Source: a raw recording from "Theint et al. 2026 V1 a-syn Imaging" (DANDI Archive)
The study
Thy1-jRGECO1a mice were injected in primary visual cortex (V1) with alpha-synuclein pre-formed fibrils, which seed aggregates like those in Lewy body dementias, or with a control solution, then imaged awake through a cranial window over the following months. It asks how cortical alpha-synuclein pathology affects spontaneous and visually evoked neuronal activity.

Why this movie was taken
It is one of many recordings, not chosen for what it shows, and may be uneventful. Awake head-fixed mouse 123, upper layers of V1, 4 months after injection; the file does not say fibrils or control. Two-photon imaging of jRGECO1a, which brightens when neurons and their processes fire; aggregates are not reported. Left: fluorescence. Right: rise above baseline (dF/F against each pixel's 30th percentile, 0% black to +60% white); its faint flickering grain is photon noise. By protocol, gratings drifting in one of 8 directions were shown to the opposite eye for 1 s, with 3 s of gray between; onset times and directions are not in the file. 150 frames, 0 to 59.6 s, each averaging 4 raw frames (10 Hz raw), an excerpt of a longer recording. Pixels 1.1 µm. Frames rigidly aligned; motion in depth remains, bleaching uncorrected; fixed contrast.

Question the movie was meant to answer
Do neurons or processes in this field change in brightness while gratings are shown, where, when, and how often?

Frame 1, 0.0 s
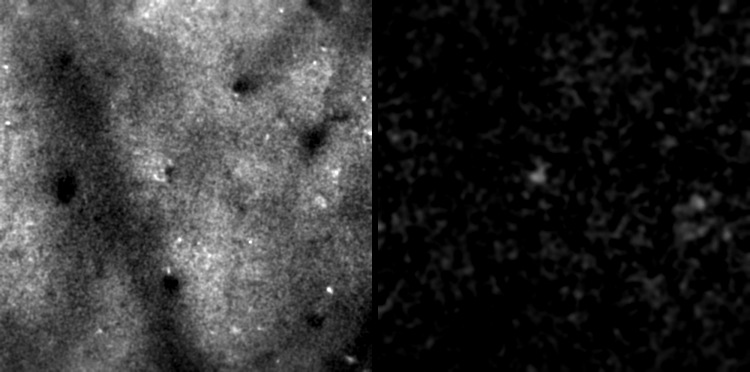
This is neuropil in the upper layers of V1, a felt of dendrites, axons and a few cell bodies from excitatory neurons that express jRGECO1a under Thy1. When these neurons fire, or their dendrites receive strong input, calcium enters and binds the sensor, which brightens within a fraction of a second and fades more slowly. Neurons in mouse V1 often prefer one grating direction, so a 1 s stimulus should recruit only some of them, although running and arousal also drive activity in awake mice. The experiment asks whether alpha-synuclein pathology changes this firing, but neither the treatment nor any aggregates can be read from this frame.

The tissue is mostly quiet now. Diffuse resting fluorescence fills the neuropil, interrupted by a broad dark band, probably the shadow of an overlying vessel, and by dark round gaps that are probably vessels in cross-section. The small steady bright points may be sensor trapped in lysosomes, known in jRGECO1a mice, or lipofuscin. Only two compact sites are clearly above baseline: one beside a small central gap, the other a looser cluster toward the right edge. Both could be cell bodies or local processes still carrying calcium from recent firing, though slight movement in depth could also brighten them.

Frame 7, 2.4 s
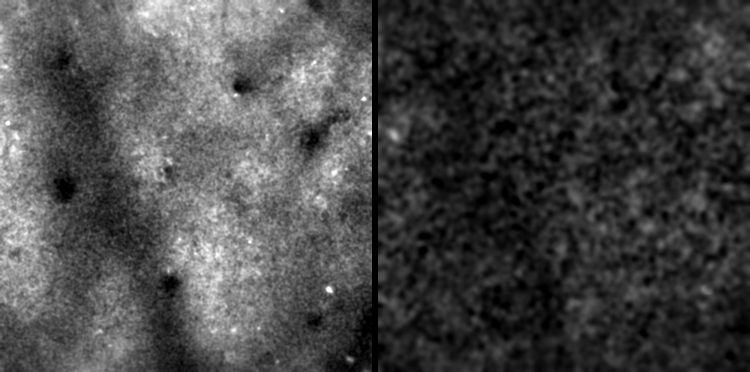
A few neurons fired in a brief, sparse burst that was nearly over by 2.0 s. The strongest, at the lower edge of the field, brightened sharply between 0.4 and 0.8 s, declined through 1.2 and 1.6 s and was almost back to baseline by 2.0 s. It appears as a ring about the size of a cell body, as expected for jRGECO1a filling the cytoplasm but excluded from the nucleus. That fast rise and slower fall, while nearby tissue stays in place, fits a short volley of spikes better than movement in depth. A second ring-shaped cell in the upper left corner responded more weakly, clearest at 1.2 s, and a small site at the left margin was active from 0.8 to 1.6 s. The last to join was a structure above the branching gap on the right, which stood out at 1.6 s and had mostly faded by 2.0 s.

The neuropil also rose faintly to about 1.2 s, dipped, and is slightly raised again now, perhaps from shared input, arousal or slight depth motion. A grating could have recruited these cells, but one episode cannot separate that from spontaneous firing. The two sites noted at 0.0 s faded by 0.4 s, so their cause remains uncertain.

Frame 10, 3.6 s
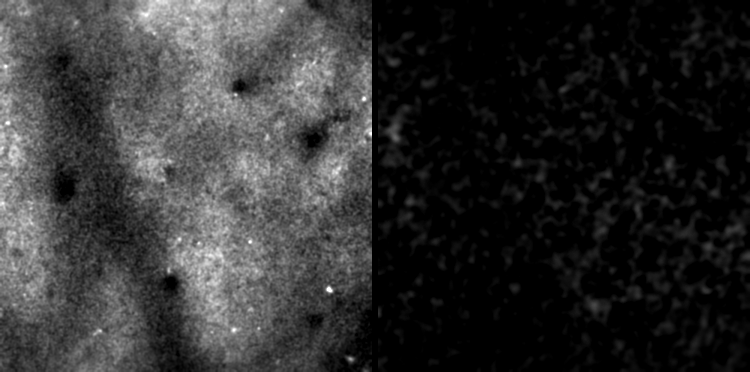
One small structure at the left margin became active, and the surrounding neuropil rose and fell with it. The structure is weakly raised at 2.4 s, peaks at 2.8 s, is still bright at 3.2 s and has nearly faded now. It is smaller than the ring-shaped cells that fired earlier, so it is probably a dendrite, a cluster of boutons or the edge of a cell body. Its outlasting the neuropil peak points to local calcium entry. The earlier ring-shaped cells stayed quiet.

The neuropil brightened broadly at 2.8 s, to about 20% above baseline, was still raised at 3.2 s and is back at baseline now. Shared synaptic input, from a grating or from arousal, could produce so brief a wave. The speed of the fall does not require movement, because in Thy1-jRGECO1a mice the signal's average half-decay was only 110–180 ms, measured under anesthesia (PMC6181368). Some movement in depth cannot be excluded. This rise follows the one near 1.2 s by only about 1.6 s, too soon for both to be onset responses to gratings spaced 4 s apart.

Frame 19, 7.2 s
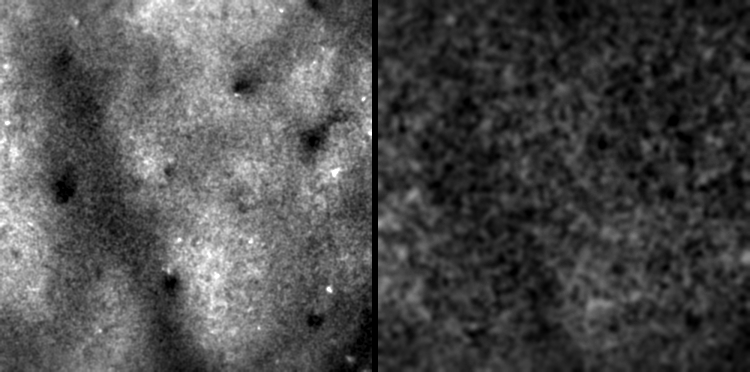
The ring-shaped neuron at the lower edge fired again, about 4 s after its first burst. It is faint at 4.4 s, bright at 4.8 s and near baseline by 5.6 s, weaker than at 0.8 s but with the same ring around a dark nucleus. The 4 s gap matches the interval between gratings, although two bursts cannot show a visual response. Just before it, a small structure in the lower right of the field is bright at 4.0 s, while the neuropil is near its lowest, and weaker at 4.4 s. Because the tissue around each barely changes, local calcium entry is likelier than depth movement.

The neuropil was modestly raised from 4.8 s and had eased almost to baseline by 6.8 s. It then jumped within 0.4 s and is now about 17% above baseline across the whole field, most in the lower half and along the left, with weak patches at the lower centre and right margin. This brisk rise resembles the one at 2.8 s and follows it by 4.4 s, close to one grating cycle. Pooled input to many fine processes, driven by a grating or by arousal, could produce it.

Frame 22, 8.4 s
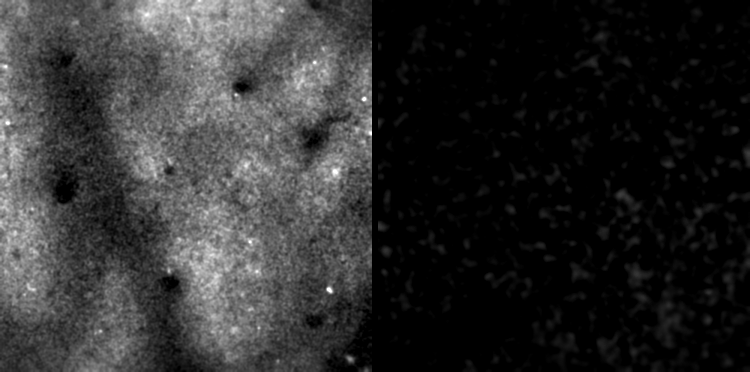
Two neighbouring compact structures near the right edge brightened together, for a single frame, just as the broad neuropil rise began to ebb. Both stand out at 7.6 s, are absent at 7.2 s and have nearly gone by 8.0 s. Their shared timing suggests two parts of one active dendrite or axon, or two small neighbouring processes. The loss within 0.4 s is not too quick for the sensor, since its average half-decay in Thy1-jRGECO1a mice was 110–180 ms under anesthesia (PMC6181368). However, the stronger one lies on a standing bright point, so a brief depth shift remains possible. The weak patch at the lower centre persisted at 7.6 s and then faded, and the ring-shaped cell at the lower edge is faintly raised at 8.0 s.

The neuropil eased at 7.6 s, fell further at 8.0 s and is now just below baseline almost everywhere. It had the same short course at 2.8–3.6 s, a broad rise of less than a second and then a dip. The repeat, about one grating cycle later, fits a response to the stimulus, with the dip as withdrawal of that shared drive, but two waves are too few to settle it.

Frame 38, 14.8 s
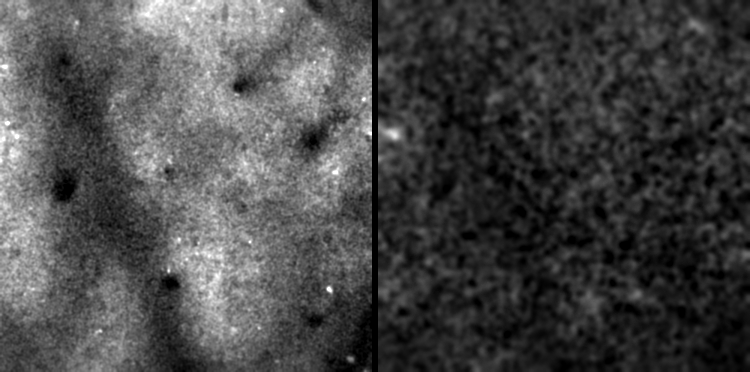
The neuropil has now swelled four times about 4 s apart, the first clear sign that the gratings drive this tissue. After the rises at 2.8 and 7.2 s, it rose broadly at 10.8–11.2 s, fell back to baseline by 11.6–12.0 s, and is high again at 14.8 s. Spacings of 3.6–4.4 s match the grating cycle. Neuropil responses to gratings are known to be more reliable than those of neighbouring cell bodies in mouse V1 (PMC5519560).

Individual structures fired between these waves. One right of centre is bright at 8.8 s, a lower left-margin site is active from 10.8 to 12.0 s, and one in the lower right flashes at 12.0 s. The clearest event is a neuron, or a large dendrite of one, near the upper right margin beside the branching gap. It is silent at 12.0 s, and at 12.8 s a compact core is bright, with a fan of fine processes spreading from it. By 13.2 s only the core remains, lasting to 13.6 s and gone by 14.8 s. This joined shape fits spiking in a small cell body with dendrites, or an apical dendrite where it branches; thin processes usually clear calcium faster than thick ones.

The left-margin structure that joined the rise at 2.8 s is active again now, once more together with the neuropil.

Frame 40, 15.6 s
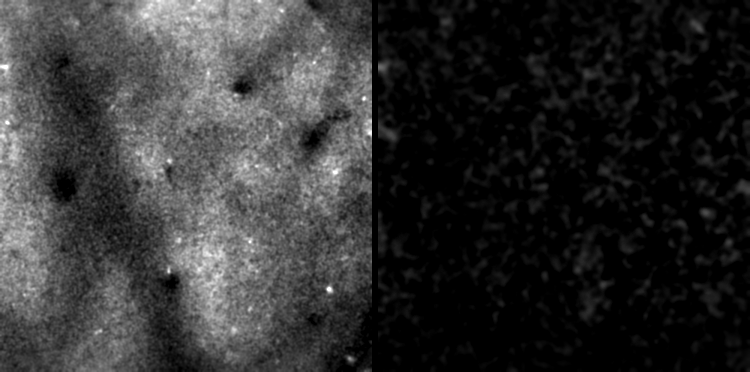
The broad neuropil rise held through 15.2 s and then collapsed, taking two small active structures with it. The left-margin structure, already bright at 14.8 s, holds at 15.2 s and is barely above baseline now. A second, near the upper right corner, is faint at 14.8 s, peaks at 15.2 s and is weak again now. Their small size fits dendrite segments or bouton clusters, and the second one's rise while the neuropil stayed steady favours local calcium entry. A fainter site higher on the left margin also appears at 15.2 s. All three are active during the wave, so a grating could have recruited them.

The neuropil fell from about 14% above baseline to baseline within 0.4 s. The waves at 2.8 and 7.2 s ended the same way, as the end of a 1 s stimulus would predict, and the sensor is fast enough to follow it. The gaps look darker, but the tissue did not shift sideways, so movement in depth may contribute without being needed.

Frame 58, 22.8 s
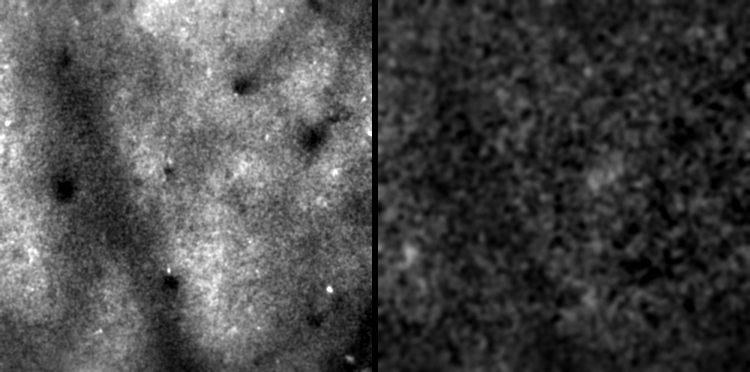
The ring-shaped neuron at the lower edge fired again, for the first time since its weak rise at 8.0 s. It is bright at 20.4 s, still raised at 20.8 s and then quiet. Counted in 4 s cycles, this burst falls at nearly the same point as those near 0.8 and 4.8 s, which suggests a link to the stimulus. Other structures fired one after another, most while the neuropil was low, so these were local events. A compact structure right of centre is bright at 17.6 and 18.0 s, and the neuron near the upper right margin that fired at 12.8 s is active again at 18.4 s. A left-margin structure is active from 20.4 to 22.0 s, and a lower-left one appears faintly at 21.6 s and is stronger now.

The neuropil stayed near baseline from 16.8 to 18.8 s, rose broadly at 19.2 s, fell back, and jumped again at 22.8 s, with a diffuse patch near the centre that could be clustered active processes. These rises follow the one at 14.8–15.2 s at roughly 4 s intervals, so the grating rhythm continues.

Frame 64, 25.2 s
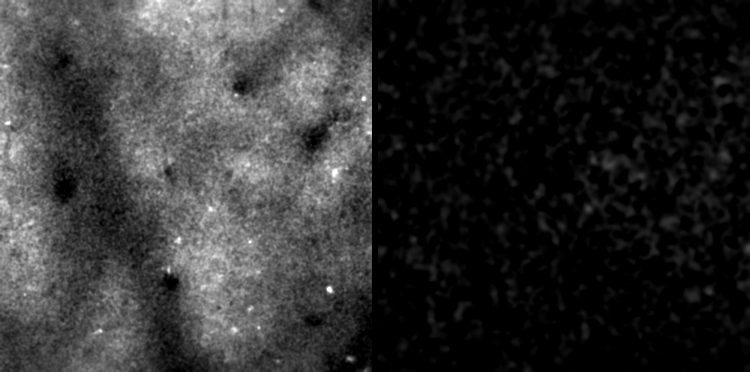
Two neurons, or large processes of neurons, fired strongly and close together, just after the neuropil rose at 22.8 s. The lower-left structure that was weakly active at 22.8 s is very bright from 23.2 to 24.4 s, with a short process trailing from it, and has mostly faded by 24.8 s. Because this sensor's signal halves within about 0.2 s in Thy1-jRGECO1a mice (PMC6181368), a plateau of more than a second implies continued spiking, and the tapered shape fits a cell body with a dendrite. A compact structure near the lower edge is also bright at 23.2 and 23.6 s and fading at 24.0 s. It is not the ring-shaped neuron, which lies about 30 µm nearer the edge and stayed quiet, so a second cell or process fired here. Their shared onset allows a common drive, possibly the grating behind the broad rise.

A looser cluster right of centre rises at 24.0 s, peaks at 24.4 s and weakens by 24.8 s. It includes the structure that fired at 18.0 s.

The neuropil fell from its peak by 23.6 s, stayed slightly raised to 24.8 s and is now near baseline.

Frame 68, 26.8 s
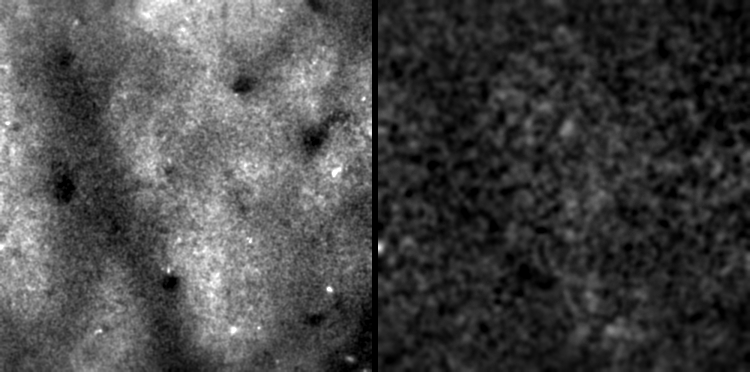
The network was quiet for about a second after the paired firing near 23.2 s, and then one small structure became active as the neuropil rose on schedule. No cell body clearly fired from 25.2 to 26.0 s, while the neuropil climbed from near baseline to slightly above it. A small structure cut by the left margin, in the lower half of the field, is faint at 26.4 s and bright now. It is the site that was active with the rise at 10.8 s. It brightened before the broad rise, which favours local calcium entry, probably in a dendrite, a bouton cluster or the edge of a cell body, though a lateral shift at the border could add to it.

The neuropil is now raised by about 14% across most of the field, 4 s after its jump at 22.8 s, with a weak compact spot above centre and soft patches at the lower centre. This timing fits another grating response. Some standing points have dimmed, so a little movement in depth may contribute.

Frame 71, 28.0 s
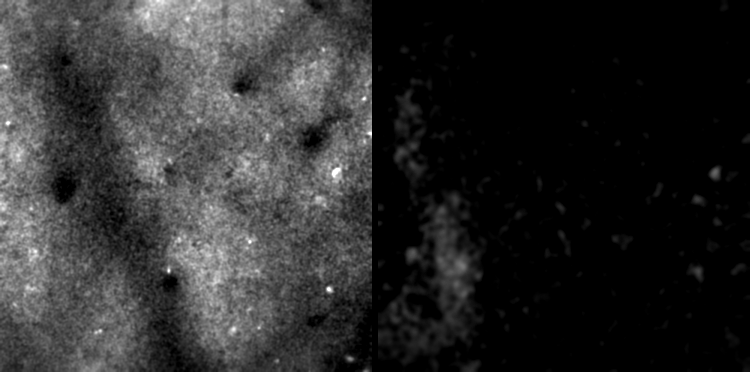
The neuropil wave ended, and no neuron clearly started firing. The left margin structure stayed bright at 27.2 s, faded at 27.6 s and has now gone, while soft patches near the centre rose weakly at 27.2 s and then vanished with the neuropil. By 27.6 s most of the field was back at baseline and it is about 8% below now, as after earlier waves, so withdrawal of the stimulus-driven input is the simplest reason.

Tissue along the left flank of the dark band behaved differently. A raised zone began at its upper part at 27.2 s, ran along the whole flank at 27.6 s, and by 28.0 s had moved inward and lower, brightening the band's edge by roughly 40% while its surroundings dimmed. Neurons could be active there, but a zone that tracks the band's edge is better explained by the overlying vessel letting more light through as it narrowed or its blood content changed. The tissue did not shift sideways, so this is a local change in the shadow rather than movement of the whole field. The standing point near the right edge flashed again at 27.6 s as the neuropil fell, as at 7.6 s, which could be its own response to the end of the stimulus or a small shift in depth.

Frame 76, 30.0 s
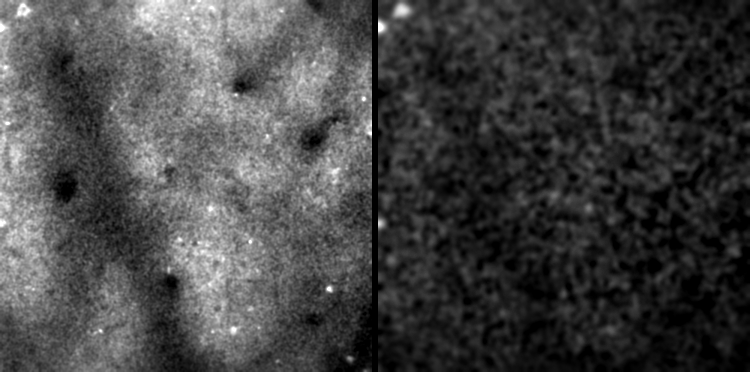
Several neurons or processes along the left side fired one after another as the network came out of its trough. A structure at the upper left margin is bright at 29.2 s, weaker at 29.6 s and gone now. A second, nearer the corner, appears at 29.6 s and is stronger now. The ring-shaped cell in the upper left corner, the one that responded weakly near 1.2 s, has just lit up with a dark nucleus, which supports spiking. A small left-margin structure in the lower half is also active; it lies about 25 µm above the one seen at 26.8 s and is the site that fired near 1 s and 20–22 s. This staggered recruitment falls between the broad grating-like rises, so a shared drive such as arousal is possible, but these events do not simply mark stimulus onset.

The raised zone beside the dark band vanished by 28.4 s, favouring a change in the vessel's shadow over calcium. The neuropil returned near baseline by 28.8 s and is now broadly raised by about 12%, ahead of its usual time in the 4 s cycle.

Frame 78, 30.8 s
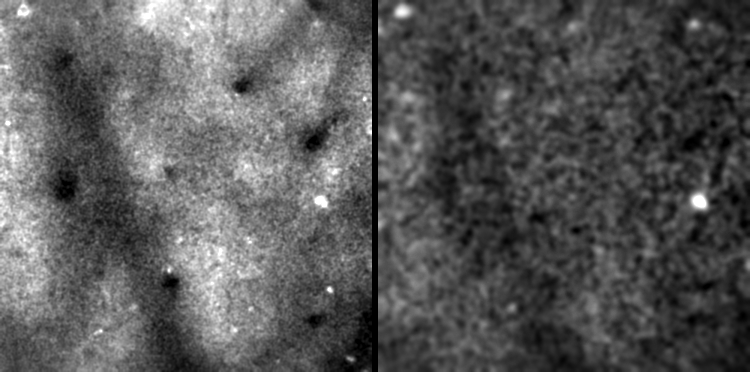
The neuropil reached its highest level of the minute so far, about 23% above baseline, one grating cycle after its 26.8 s rise. It had been climbing for over a second, so arousal or other shared input probably added to the visual drive. The rise is strongest along the left and lower field.

The recruitment on the left side is ending, while another neuron, or a large process of one, fires strongly on the right. The ring-shaped cell in the upper left corner is brightest at 30.4 s and only partly faded now. With a sensor this fast, a signal lasting about a second suggests repeated spiking rather than slow clearance. Its neighbour at the margin and the small lower-margin structure also last through 30.4 s, then are nearly gone. A further small site on the upper left flank is clear only at 30.4 s.

The new structure, below the branching gap, is absent at 30.4 s and now very bright, in raw fluorescence too. Its strength and abrupt onset far exceed the neuropil change, favouring a burst of spikes in a small cell body or thick dendrite. It appears with the broad rise, as does a weak site near the upper right corner that also joined the wave at 15.2 s, so a grating may have recruited both.

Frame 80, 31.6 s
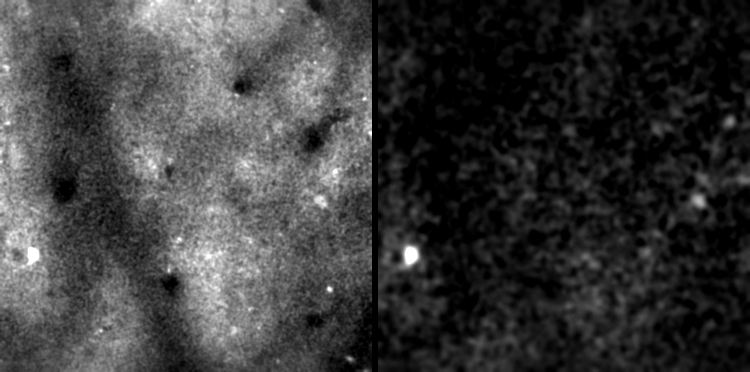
Activity passed from the right side to the left as a second strong event began while the first wound down. The neuron near the left margin, in the lower half of the field, is absent at 30.8 s, bright at 31.2 s and brighter now. It is the cell that fired at 23.2 s, with the same tapered shape beside the same dark round gap. It strengthens while the surrounding neuropil darkens, which favours calcium entry from a spike burst over a shift in depth.

The structure below the branching gap is as bright at 31.2 s as at 30.8 s and is much weaker now, so its spiking probably continued through 31.2 s and then stopped. The ring-shaped cell in the upper left corner was nearly silent by 31.2 s.

The neuropil fell in two steps from its peak at 30.8 s and is now only slightly raised, mostly in the lower field, the usual sequel to a broad rise. The left neuron's two strong bursts, near 23.2 and 31.6 s, both began as a wave ebbed, which fits a late response to some gratings, but two bursts cannot show it.

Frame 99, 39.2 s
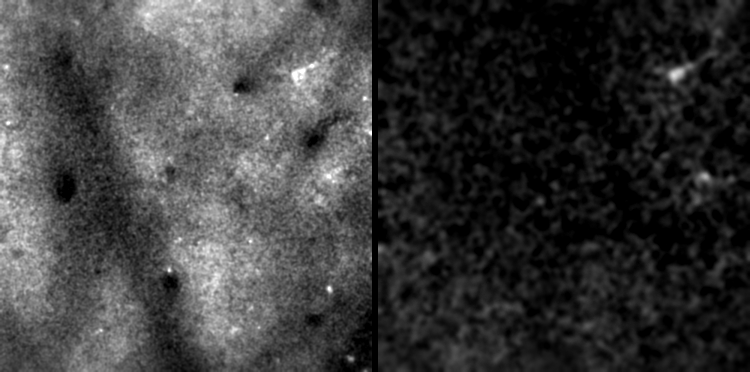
Two neurons that fired one after the other near 31 s were recruited again, and other cells fired between. The lower-left neuron stayed bright to 32.0 s, nearly faded at 32.8 s, fired a second burst at 33.2 s that decayed to 34.0 s, was silent at 35.2 and 36.8 s, and is bright again at 37.6 and 38.0 s. The structure below the branching gap flashed alone at 36.4 s and fired with it at 37.6 s, fading by 38.8 s. Their joint firing suggests a shared drive. However, it recurs about 6.4 s after the first pairing, not a multiple of the grating cycle, so a repeated grating is unlikely to be the whole cause. A compact structure at the top edge also fired at 32.4 s.

A neuron above the branching gap is now active, its body joined to a thin process toward the upper right corner, probably a dendrite, which favours spiking. A separate small site below the gap, near the standing bright point, is active with it.

The neuropil bottomed out at 34.0 s, rose broadly at 34.8–35.2 s together with the left-margin site that had joined the waves at 2.8 and 14.8 s, fell to its lowest at 36.0 s, and is weakly raised now. The rises at 30.8, 35.2 and 39.2 s keep the 4 s spacing, though the last is small.

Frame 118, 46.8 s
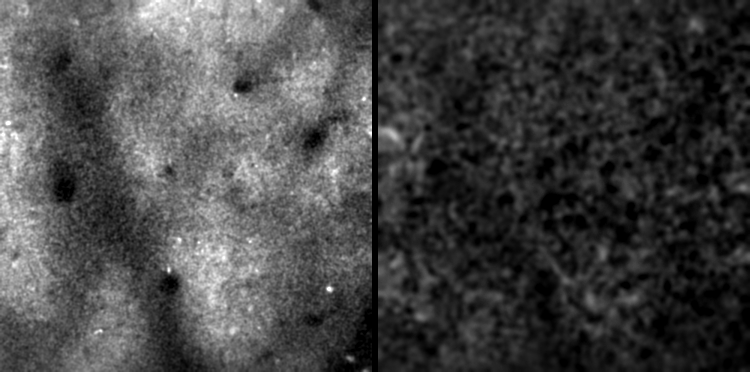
Neurons and processes kept firing one or two at a time while the neuropil rose at 42.8 s and again now, 4 s apart. The neuron above the branching gap and its process are back at baseline by 40.4 s. At 41.6 s, two separate compact sites are active: one just left of centre, and the neuron at the right margin near the branching gap that fired at 12.8 s. Both are gone by 43.2 s. The lower left-margin site that fired at 10.8 and 26.8 s is active again at 42.8–43.2 s. A compact spot right at the standing point near the right edge is bright at 42.8–43.6 s; it is not the structure that fired at 30.8 and 37.6 s, which lies about 35 µm away.

The field dipped to about 10% below baseline at 44.0 s. The ring-shaped neuron at the lower edge then fired at 44.8 s, again at its usual point in the 4 s cycle and about 2 s after the neuropil peak. It was silent at 45.6 s, when the neuropil was low once more.

The neuropil is now broadly raised, with an arc near the left margin at the site that had joined several earlier waves, and a thin line at the lower centre, probably a dendrite or axon. The gaps change little in outline, so grating-driven shared input is the likelier cause.

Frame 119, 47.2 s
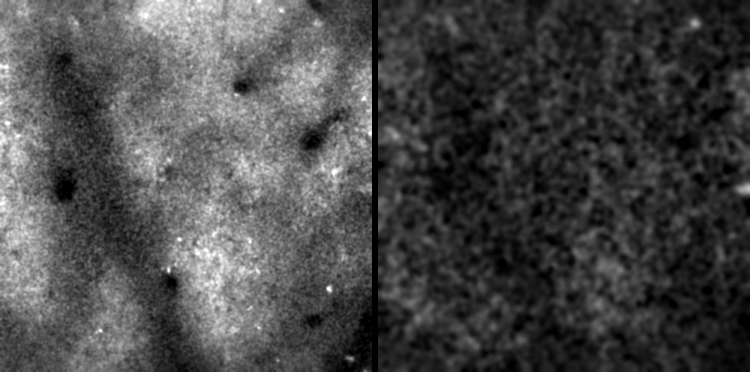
The broad neuropil rise continued at about 15% above baseline, and a small structure cut by the right margin, below the level of the branching gap, became clearly active within it. It was already raised at 46.8 s and is now the strongest site in the field. Its neighbours hardly changed, which favours local calcium entry, probably in a dendrite, a bouton cluster or the edge of a cell body. A compact site near the upper right corner, also weakly raised before, has strengthened too. The same site peaked late in the waves at 15.2 and 31.2 s, so gratings may drive it, though not every one.

The arc near the left margin has weakened and the thin line at the lower centre has disappeared. Such losses within 0.4 s are expected when firing stops, because the sensor's average half-decay in Thy1-jRGECO1a mice was 110–180 ms under anesthesia (PMC6181368). A small shift in depth could hasten them but is not required.

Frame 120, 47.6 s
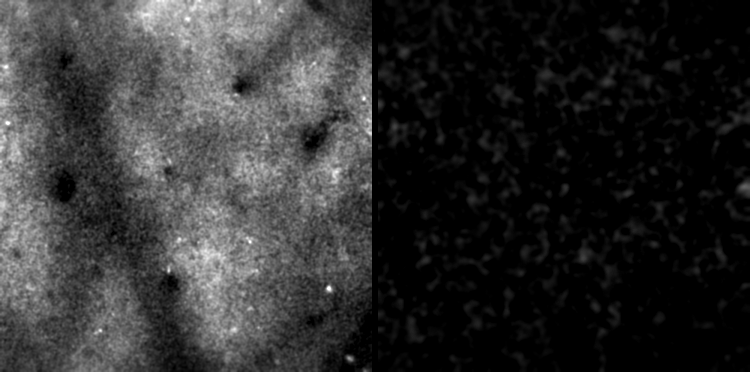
The stimulus-linked neuropil wave ended: the whole network dimmed within 0.4 s, no neuron clearly began firing, and the two small events under way lost much of their signal. The right-margin structure is still above baseline while its surroundings are not, which fits calcium left over from the entry seen at 47.2 s. The compact site near the upper right corner is no longer distinguishable.

The neuropil fell from about 15% above baseline to just below it almost everywhere. Waves at 2.8, 15.2, 27.2 and 42.8 s ended in the same abrupt way at the same point in the 4 s cycle, which points to withdrawal of shared input when the grating stops. The sensor is fast enough in these mice to follow such a drop. The gaps and standing points vary a little from frame to frame, so a small movement in depth may add to it, as may a change in blood volume, which would absorb light.

